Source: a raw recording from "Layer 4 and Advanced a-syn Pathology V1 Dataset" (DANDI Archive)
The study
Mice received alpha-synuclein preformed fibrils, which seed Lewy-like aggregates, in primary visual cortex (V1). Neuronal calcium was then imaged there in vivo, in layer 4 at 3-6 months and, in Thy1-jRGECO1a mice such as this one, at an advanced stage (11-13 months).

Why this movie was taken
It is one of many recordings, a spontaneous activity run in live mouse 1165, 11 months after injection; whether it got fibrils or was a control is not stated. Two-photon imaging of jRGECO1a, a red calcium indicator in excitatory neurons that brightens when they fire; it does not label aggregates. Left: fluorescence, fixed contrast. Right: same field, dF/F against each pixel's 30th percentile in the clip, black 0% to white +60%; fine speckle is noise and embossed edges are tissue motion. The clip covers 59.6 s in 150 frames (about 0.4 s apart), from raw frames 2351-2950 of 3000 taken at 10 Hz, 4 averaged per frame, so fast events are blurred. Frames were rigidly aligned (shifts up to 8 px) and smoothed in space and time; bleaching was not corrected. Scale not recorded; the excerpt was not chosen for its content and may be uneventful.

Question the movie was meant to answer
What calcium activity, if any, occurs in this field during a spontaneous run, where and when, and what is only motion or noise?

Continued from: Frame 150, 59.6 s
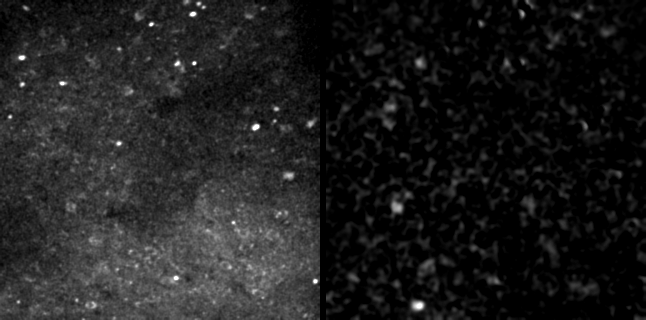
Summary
Excitatory neurons in visual cortex spike without a stimulus. Calcium enters through voltage-gated channels, brightens jRGECO1a, and is then pumped out and buffered. Two kinds of activity appear here. First, the neuropil brightens across the whole field every 2-4 s, for example at 14.4, 17.2, 22.0, 39.6, 51.2 and 56.0 s, by about 10% from trough to crest. Grains hold their brightness within 1-2% on average and fine structure barely changes, so these lifts are mostly calcium in axons and dendrites, not movement through the focal plane. Second, single somata fire sparsely. A left-centre neuron peaked at 15.6, 17.6, 20.0, 32.0, 49.6 and 56.4-56.8 s, often just after a neuropil crest. A lower-left neuron fired at 15.2 s and again from 51.2 to 53.2 s, in at least two bursts, clearing by 54.4 s. A lower-right neuron fired at 26.0 and 54.0 s. Two adjacent lower-edge neurons fired in turn, one at 4.0, 16.8, 31.2, 50.4 and 55.6 s, the other at 15.6, 52.8 and from 58.4 s to the end.

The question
The movie answers this largely. Somatic transients occur, mostly left of centre and in the lower half; the best evidence is at 15.2-17.2, 18.8-21.6, 26.0-27.6 and 51.2-55.2 s. Timing is partly shared: three left-half somata peak together at 15.2-15.6 s, several bodies near 44.0 s, and an upper-right edge soma rises with the lifts. A lower-right corner soma fires mainly between them (23.2, 27.6, 38.8, 46.8 s) while its neighbours stay constant. The first 1.6 s are dominated by real movement and defocus, and focus loss adds to the lift at 28.8 s. Grain edges are displacement and fine speckle is noise. A grain-sized left-centre body that swells slowly (25.6, 37.2, 44.0 s) is uncertain. Exact synchrony, spike counts and any effect of aggregates remain unresolved.

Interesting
1. Neuropil lifts recur at roughly 0.3-0.5 Hz and fine detail softens slightly as some begin. In other work neuropil calcium follows the local field potential and slow oscillations (PMC9950142) and is more coherent across V1 than firing of cell pairs (PMC5519560). A slow population rhythm is likely (moderate confidence), but its state dependence and the role of movement are unknown. Local field potential, pupil and locomotion records with a calcium-independent channel would test this.

2. Somata relate differently to the lifts: some rise with them, the left-centre neuron often just after, and the corner soma between them (moderate confidence; one minute, few cells). Longer recordings would show whether these preferences are stable.

3. The lower-left neuron kept its calcium high for 2 s. Repeated firing is likely, but altered excitability would be a guess. In another fibril model, cortical neurons showed more spontaneous activity and synchrony (PMC8643497), so comparing event rates and soma-neuropil coupling in treated and control mice would be informative.

